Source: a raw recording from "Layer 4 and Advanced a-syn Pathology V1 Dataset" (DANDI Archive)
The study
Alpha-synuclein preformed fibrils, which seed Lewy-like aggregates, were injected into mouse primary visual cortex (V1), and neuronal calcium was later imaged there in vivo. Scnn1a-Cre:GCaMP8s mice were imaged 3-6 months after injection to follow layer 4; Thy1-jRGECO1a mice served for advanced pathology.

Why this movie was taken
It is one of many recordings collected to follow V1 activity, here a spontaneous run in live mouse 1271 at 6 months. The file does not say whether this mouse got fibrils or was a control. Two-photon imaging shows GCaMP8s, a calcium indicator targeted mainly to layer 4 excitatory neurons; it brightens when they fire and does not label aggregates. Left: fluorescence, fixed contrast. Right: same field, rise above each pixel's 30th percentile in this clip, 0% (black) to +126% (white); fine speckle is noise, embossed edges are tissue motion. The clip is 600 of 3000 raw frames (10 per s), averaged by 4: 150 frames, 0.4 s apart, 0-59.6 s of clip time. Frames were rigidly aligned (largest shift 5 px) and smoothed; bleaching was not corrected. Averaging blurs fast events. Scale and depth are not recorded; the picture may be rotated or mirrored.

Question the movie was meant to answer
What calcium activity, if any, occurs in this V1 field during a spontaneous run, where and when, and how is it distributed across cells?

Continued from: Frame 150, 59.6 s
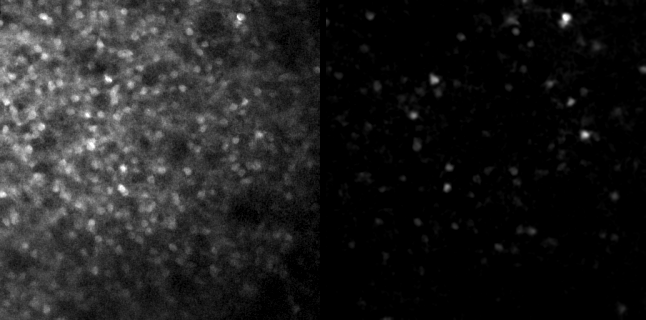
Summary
This V1 field holds hundreds of GCaMP8s-expressing neurons, probably mostly layer 4 excitatory cells. Spiking lets calcium in through voltage-gated channels and brightens the soma; clearance then dims it. In V1 generally, thalamic and recurrent excitation drive these cells while inhibition keeps firing sparse.

Here a scattered minority was active at any moment. After a lull near 1.6 s, a first bout peaked near 4.0 s and broke into turnover. A second began after 14.4 s, was broad by 16.8 s, was renewed near 19.2 and 21.6 s, and ended over 22.4-23.6 s, when the set of cells in focus probably changed too. Smaller waves followed near 26-27 and 30.0-31.6 s, with a joint onset at 35.2 s. After a lull near 42.0 s a third broad bout peaked near 45.6 s, and a short burst came at 54.8-55.2 s. Quieter spells fell near 25.2, 28.0, 52.8 and 56.0-58.4 s. Some neurons flared for about a second; others stayed bright for many seconds, probably by firing repeatedly. The number of active cells swings more than chance overlap of independent cells would give, so excitability is probably shared in part, perhaps through thalamic, recurrent or arousal-related input, while mismatched neighbours indicate cell-specific drive. Adaptation, inhibition or changing input could retire active cells.

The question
The movie answers this partly. Spontaneous calcium activity clearly occurs throughout the clip, in scattered cells of both densely and dimly labelled tissue, with most somata near their own baselines. The active set changes: compare the few strong cells at 0.0 s, the broad bouts at 16.8 and 45.6 s, the sparse set at 24.8 s, the close lower-margin pair at 36.0 s and the different set at 59.6 s. No burst includes most of the population. The diffuse signal between somata collapses at moments such as 23.6, 27.6 and 32.0 s. These drops do not behave like dimmer illumination, so they may be brief lulls of axonal and dendritic activity, with focal movement a rival at 23.6 and 27.6 s. Exact spike timing, weak responses and true synchrony remain unresolved, because of averaging, motion and probable small changes of depth, above all near 23 s. Unknown treatment and unlabelled aggregates mean it cannot show any effect of synuclein pathology.

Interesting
First, some neurons stay bright for many seconds, such as the upper-edge cell from about 35.2 to 41.2 s. This could mean sustained firing, or impaired calcium clearance. I am confident of the persistence, not its cause. Faster imaging with targeted electrical recording, compared between fibril and control mice, would separate these.

Second, close neighbours rise and fall on different schedules at some times and together at others. In the lower-margin pair, one cell rose as the other fell over 30-32 s, yet both rose at 35.2 s. Partly separate inputs or different excitability could explain this. I am fairly confident, although signal from surrounding tissue could mix. Neuropil-corrected traces from the unaveraged recording and single-cell photostimulation would test independence and coupling.

Third, distant neurons sometimes rise together, and three that rose at 54.8-55.2 s were raised together again at 59.6 s. They could form an ensemble or share sensitivity to arousal. My confidence is low for these three, because two episodes could coincide by chance and one of them was also active alone near 49-52 s. Correlations across all 3000 frames against shuffled data, with pupil and running records, would test it.

